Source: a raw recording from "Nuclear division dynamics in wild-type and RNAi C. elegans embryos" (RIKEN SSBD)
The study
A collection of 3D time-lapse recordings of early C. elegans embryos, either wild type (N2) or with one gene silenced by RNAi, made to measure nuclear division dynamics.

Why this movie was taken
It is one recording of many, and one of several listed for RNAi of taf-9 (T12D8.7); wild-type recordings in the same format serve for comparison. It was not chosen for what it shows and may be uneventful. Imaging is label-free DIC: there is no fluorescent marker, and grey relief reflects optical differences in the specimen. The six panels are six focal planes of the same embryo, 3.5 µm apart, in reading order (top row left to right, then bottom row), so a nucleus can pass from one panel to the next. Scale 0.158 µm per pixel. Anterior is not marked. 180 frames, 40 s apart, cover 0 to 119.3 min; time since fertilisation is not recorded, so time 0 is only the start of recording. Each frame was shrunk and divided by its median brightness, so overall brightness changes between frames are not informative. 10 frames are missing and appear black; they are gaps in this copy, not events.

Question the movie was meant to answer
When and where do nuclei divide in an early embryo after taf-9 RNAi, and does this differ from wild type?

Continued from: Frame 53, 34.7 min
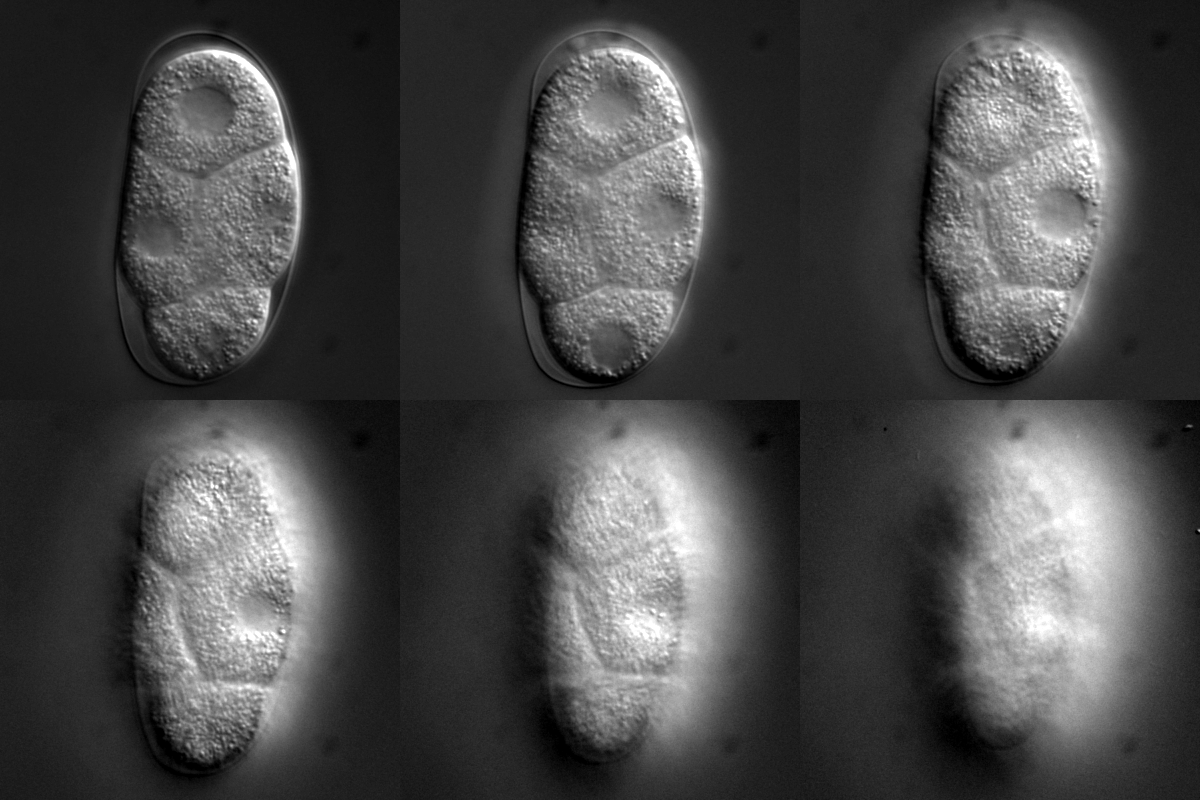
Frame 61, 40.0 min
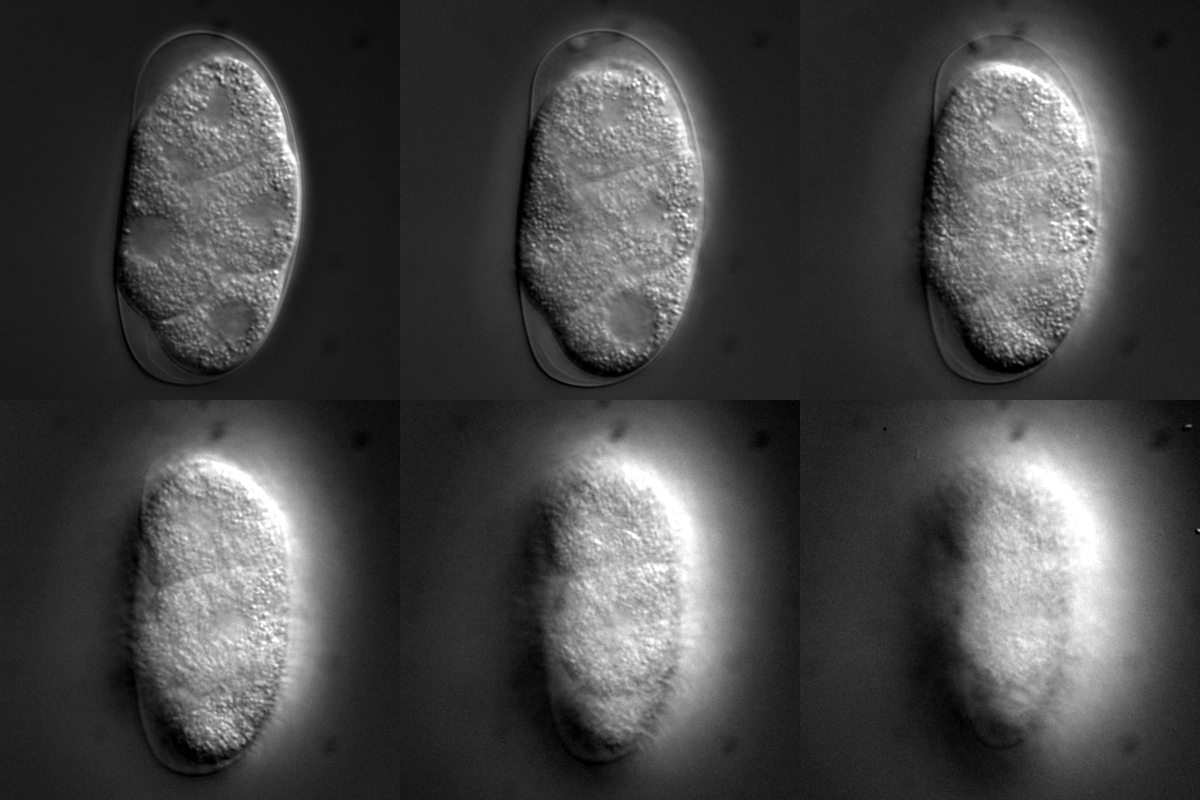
ABa and ABp have entered mitosis first, while P2 stays in interphase. Their nuclei stay visible to 38.0 min, but by 40.0 only smaller, ill-defined yolk-free patches remain, so both envelopes probably broke down in this interval. That is about 15 min after AB's breakdown, close to the wild-type cycle, so taf-9 RNAi shows no obvious delay. ABa's small patch recurs through the first three planes, perhaps a spindle pointing partly in depth; wild-type AB daughters divide roughly left-right. No furrow is visible. EMS's nuclear state is uncertain.

Meanwhile the cells rearrange. From 35.3 to 36.7 min the EMS-P2 boundary tilts and P2 shifts toward ABp's flank, while ABp's straight contact with EMS bows into a rounded front in the deeper planes. Rising cortical tension before mitosis probably rounds ABp, with neighbours yielding inside the shell. By 40.0 deep boundaries have changed and the anterior gap has widened, suggesting further rounding or a slight roll of the embryo.

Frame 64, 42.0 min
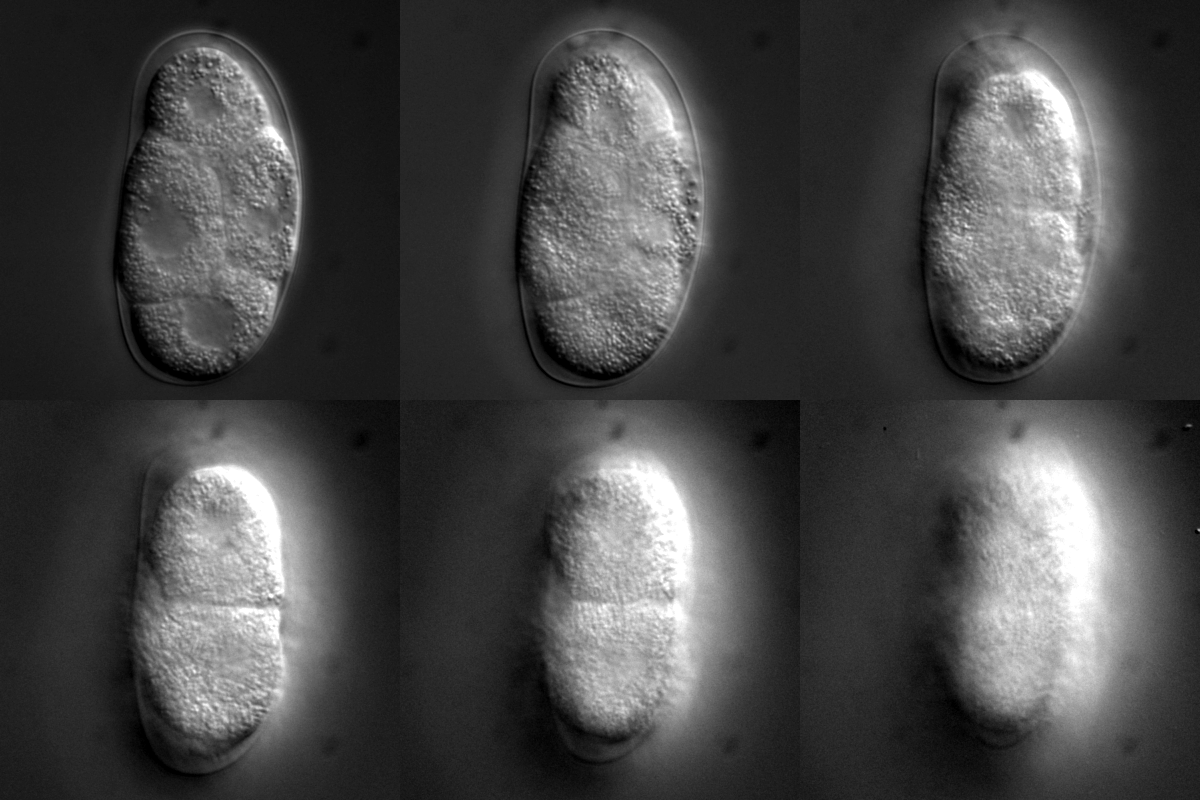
ABa and ABp are probably in late anaphase to cytokinesis along the viewing axis, taking the embryo toward six cells. Each now has a smooth, yolk-free region in both a shallow and a deeper plane, which supports the earlier reading of a spindle pointing in depth. Their new cleavage planes would lie nearly parallel to the focal planes, so furrow closure cannot be confirmed.

The cells change shape quickly. By 41.3 min notches flank the shallow ABa lobe as it pushes into the anterior gap. In the deeper planes, a straight interface sharpens between ABa- and ABp-derived cells. The deep ABp part extends posteriorly beneath P2, whose nucleus fades from the second plane but stays defined in the first. P2 is probably being displaced toward the shallow side, and the posterior gap shrinks.

EMS, probably the cell opposite ABp, rounds up while its broad smooth region moves inward from the cortex, perhaps approaching mitosis. P2 remains in interphase, so AB-first order persists without an obvious taf-9 delay.

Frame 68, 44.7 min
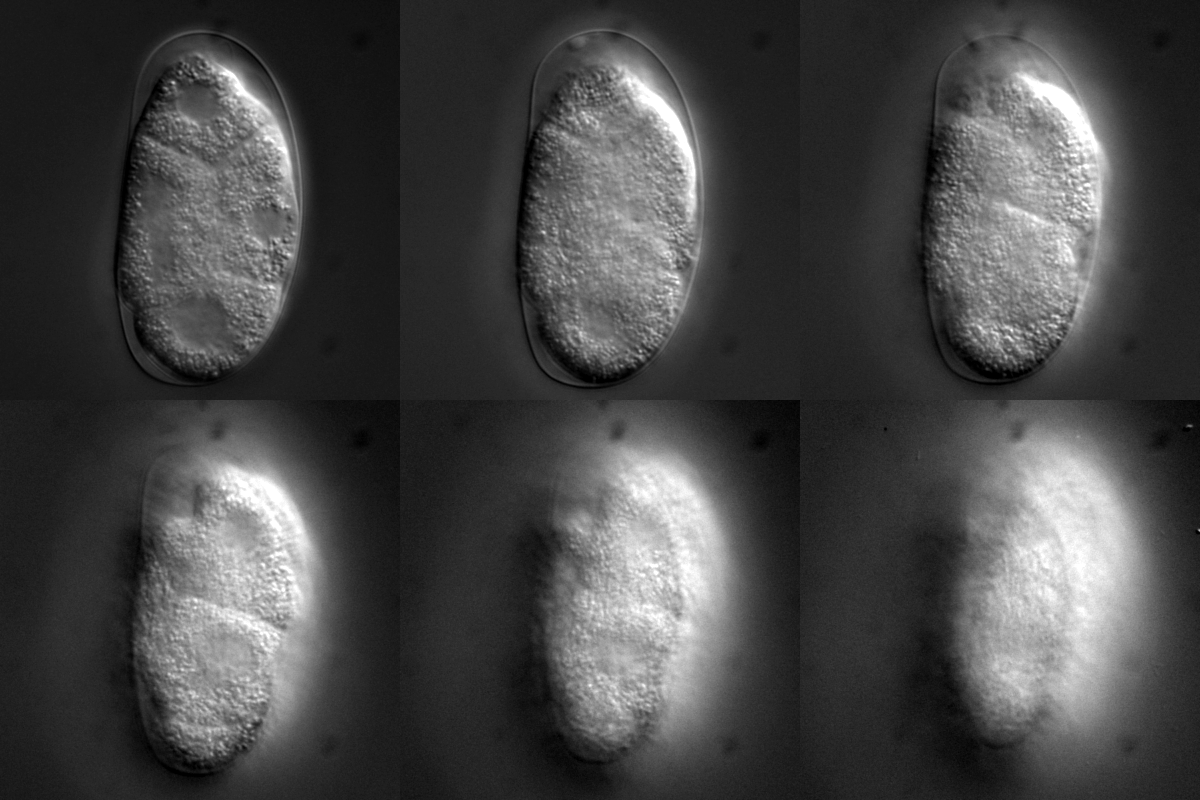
EMS is entering mitosis while the ABa and ABp daughters return to interphase. The broad EMS nucleus keeps its definition at 42.7 min, blurs and stretches lengthwise by 43.3-44.0, and has merged into granular cytoplasm by 44.7, so its envelope has probably broken down; chromosomes and furrow are not visible. EMS follows the AB cells by several minutes, the normal order. P2 still has a defined nucleus. It now also shows in the second plane, which weakens the idea that P2 was being displaced steadily toward the shallow side.

Yolk-free nuclei sharpen in the shallow ABa and ABp daughters and in both deep ones, supporting divisions along the viewing axis and a six-cell embryo.

From 43.3 min the deep ABa-ABp interface tilts, and the deep ABa daughter pulls away from the anterior shell opposite the ABp side while its shallow sister stays at the pole. This resembles the wild-type left-right skew, probably driven by actomyosin cortical flow, though handedness is unverified. No taf-9 defect is evident.

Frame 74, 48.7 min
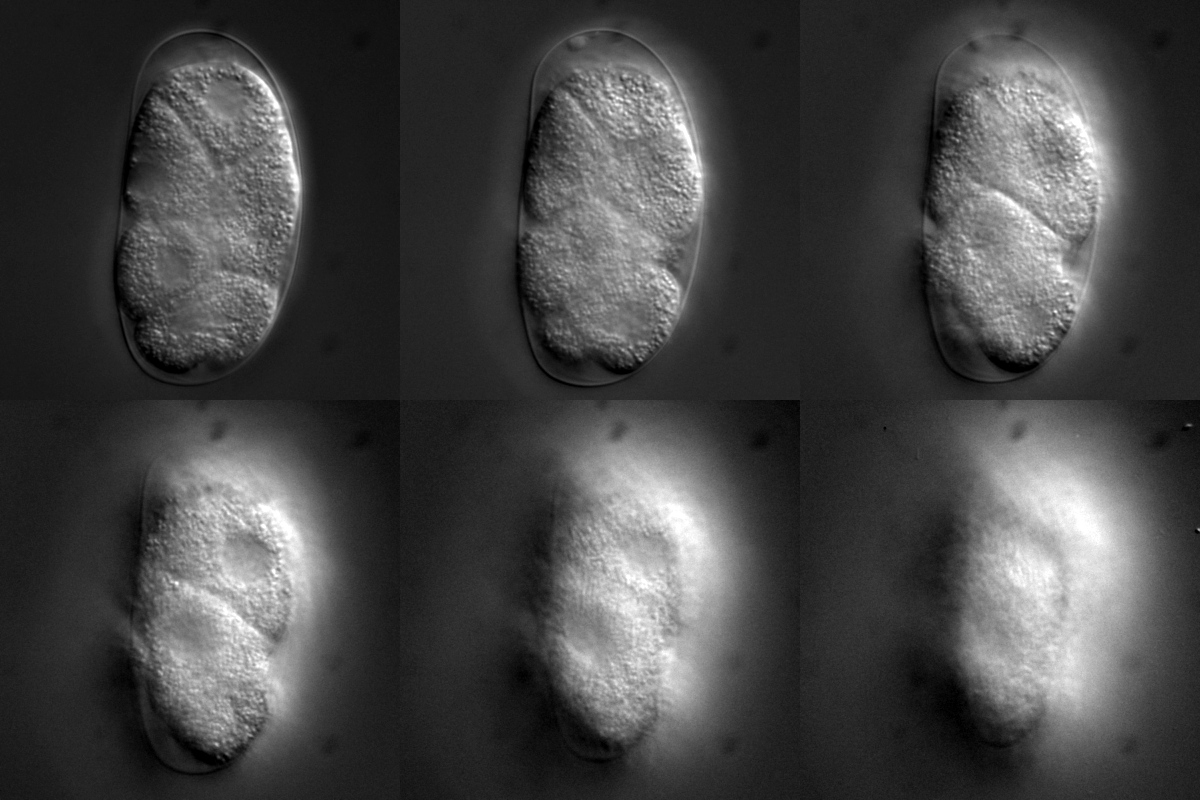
EMS has divided along the embryo's long axis, probably into MS and E, and P2 is now following. At 45.3 min EMS's yolk-free region is stretched along its ventral side, suggesting anaphase. A flank furrow with an inner boundary appears by 46.7, and by 48.7 the posterior daughter, E, has a clear nucleus. In wild type, Wnt and Src signals from P2 orient this division and specify E as gut, though fate cannot be read here.

P2's smooth central region is still compact at 47.3. By 48.7 it has become a band across the cell and the posterior pole is notched, suggesting anaphase with early cytokinesis toward C and P3. P2 thus trails EMS by a few minutes, as expected.

The deep ABa daughter's nucleus sharpens in interphase as that cell spreads back into the anterior gap, while its boundary with the deep ABp daughter tilts further.

No taf-9 defect is evident, but division timing so far is a weak test. The marked slowing of the gut lineage belongs to E's daughters, Ea and Ep, which cycle in about 40-42 min against 22-24 min for MS's daughters (PMC4152275); E's own cycle is not expected to show it.

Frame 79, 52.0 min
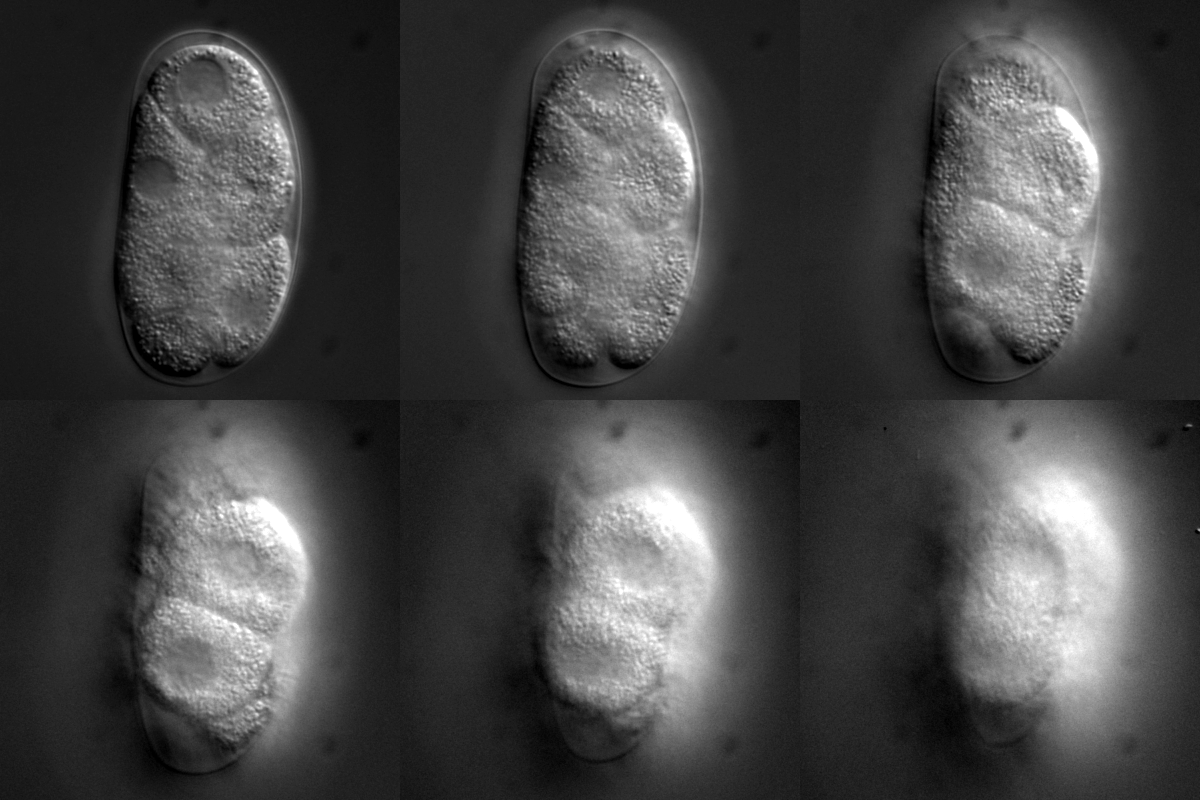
P2 has divided into two cells at the posterior pole, confirming the anaphase reading and bringing the embryo to about eight cells. The polar notch deepens between 48.7 and 50.0 min, and two lobes persist through 52.0. The lobe on the dorsal flank is probably C and the ventral one P3, as in wild type, although their nuclei are not yet crisp. MS has rebuilt its nucleus, which sharpens on the ventral flank by 50.7-52.0 min. E's nucleus fades from the first plane, so its cycle timing cannot be judged yet.

The shallow ABa daughter keeps a large interphase nucleus and spreads into the anterior gap, while its deep sister withdraws posteriorly and bulges toward the dorsal flank, strengthening their anterior-posterior skew. Both deep AB daughters become more compact, probably through rising cortical tension. The deep ABa daughter's outline softens by 51.3-52.0 min, perhaps approaching mitosis, but its nucleus may simply be shifting in depth. No taf-9 defect is evident.

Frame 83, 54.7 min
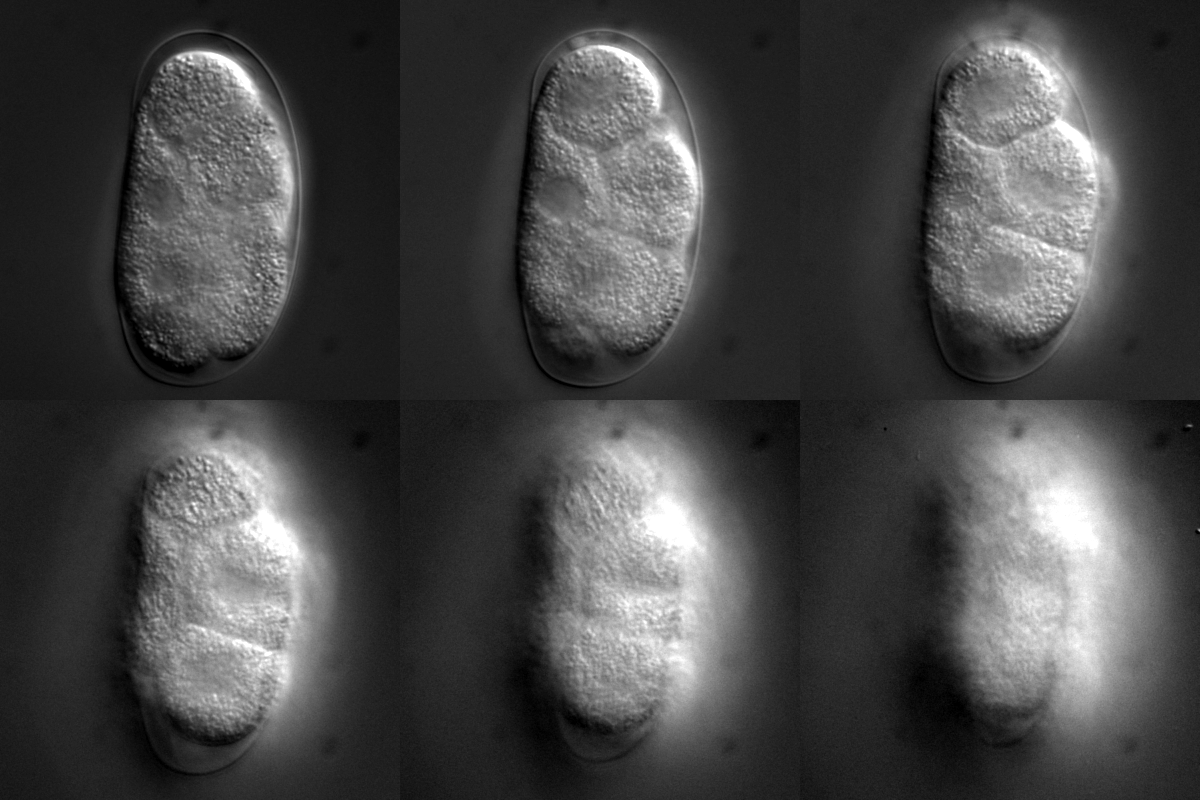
The whole cell cluster is probably rolling about its long axis inside the shell, with the dorsal flank turning toward the shallow side. Focus drift would shift every cell the same way, but here cells move in opposite directions. The shallow ABa daughter sinks from the first plane into the second to fourth, and the MS nucleus passes from the first to the second. Meanwhile the deep AB daughters' boundary rises into the second plane, and C's yolk-free region leaves the first. The turn is fastest around 52.7-53.3 min. Rounding and cortical flow in the AB cells could drive it, though passive settling of the cells is possible.

The AB daughters keep broad yolk-free regions, but by 54.7 min these look softer and sometimes elongated, so the next AB mitoses may be near, about 15 min after the previous envelope breakdown. No chromosomes or new furrows are visible. The softened outline at 52.0 min may partly reflect this turning. E's nucleus is indistinct on the posterior ventral side while the cells turn, so its cell-cycle phase cannot be read.

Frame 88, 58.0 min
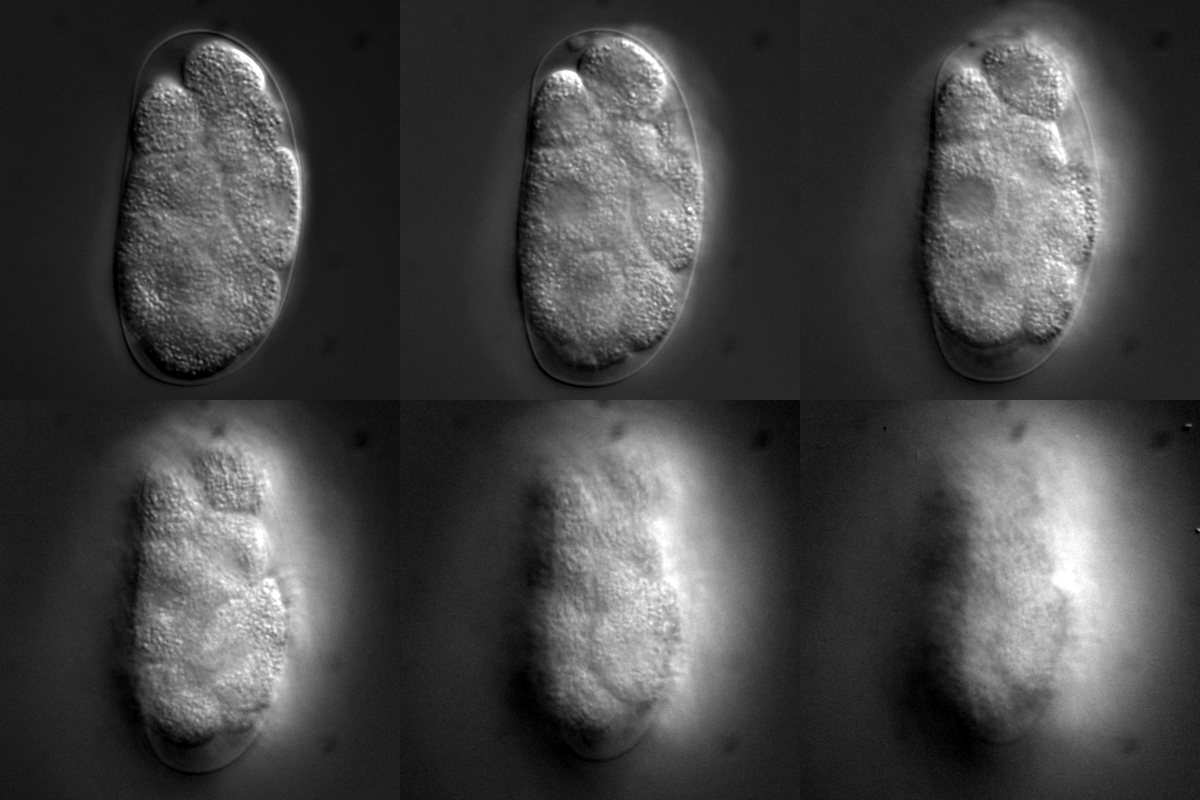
The next AB round is under way, taking the embryo from eight cells toward twelve. The anterior ABa daughter divides most clearly: its yolk-free region is still broad at 54.7-55.3 min, its anterior surface notches at 56.7, and by 58.0 a deep cleft separates two rounded lobes in the first four planes. One stays at the pole and the other lies on the ventral flank. This furrow comes about 15-16 min after the preceding AB divisions, so taf-9 RNAi causes no obvious delay.

The other AB daughters probably divide almost synchronously. Their straight deep boundary disappears between 56.0 and 56.7 min, and new curved interfaces and bulges appear along the dorsal flank, though turning makes sister pairs hard to match.

MS keeps a crisp interphase nucleus, preserving AB-before-MS order. Its movement from the second plane into the third supports continued rolling, perhaps helped by dividing cells pushing within the shell. A posterior ventral cell behind MS also keeps an interphase nucleus at 57-58 min, while every AB cell nearby is dividing. Its position and phase make it probably E, so both EMS daughters are still waiting in interphase.

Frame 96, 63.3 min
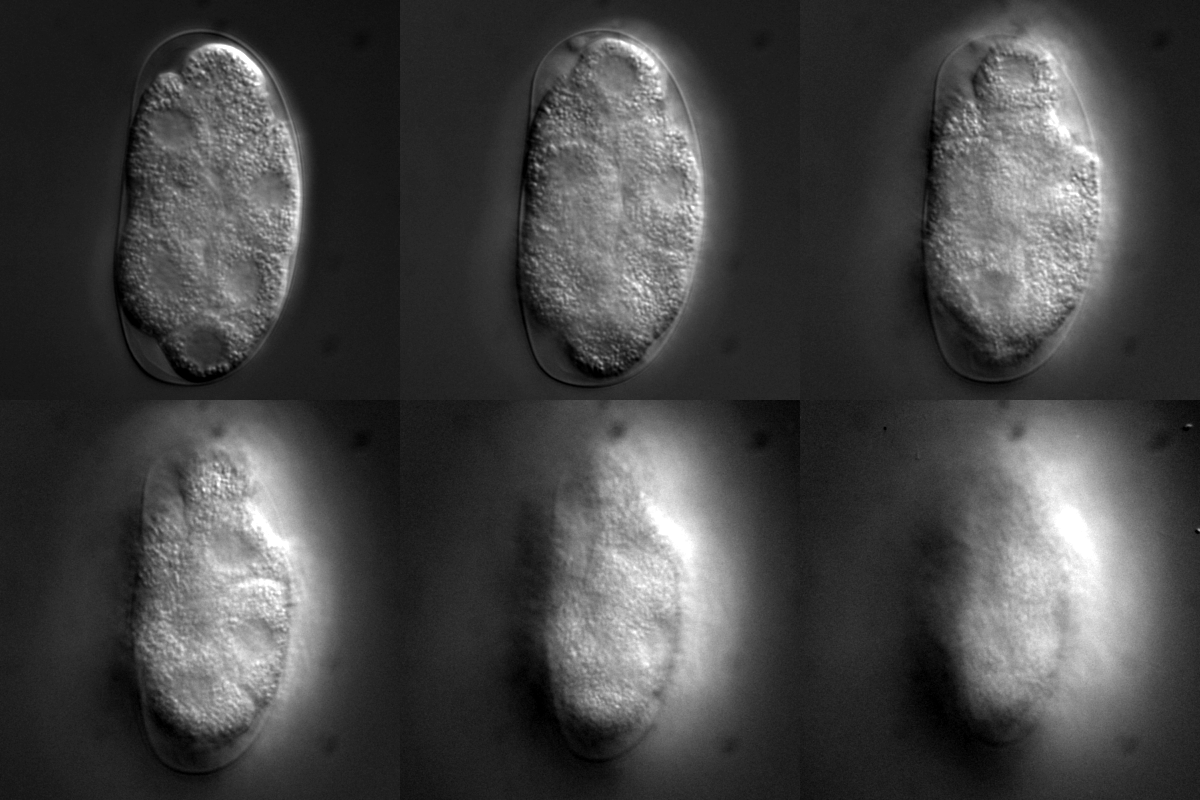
The AB granddaughters finish their division round and return to interphase, while MS is entering mitosis, so the embryo is near the twelve-cell stage. The anterior cleft fills between 58.7 and 60.6 min as the ventral lobe flattens against its neighbours, probably as cytokinetic tension falls and adhesion spreads. Yolk-free nuclei re-form from about 60 min. By 63.3 they are clear in both anterior lobes and in dorsal-flank cells, two of which meet at a newly sharpened deep interface.

MS's nucleus is distinct through about 61 min, then gives way to a broader, ill-defined smooth region by 62.0-63.3. Envelope breakdown would fit, about 16 min after EMS divided, though cell movement could contribute. The posterior ventral cell, probably E, softens too but still shows a compact smooth centre in the third plane at 63.3, so E trails MS slightly, as in wild type.

A small cell rounds into the posterior pole with a crisp interphase nucleus from 60 min, as a gap opens on its ventral side. It is probably P3, because a second, larger yolk-free nucleus dorsal to it would then be C's. Both P2 daughters thus remain in interphase behind the AB and MS cells.

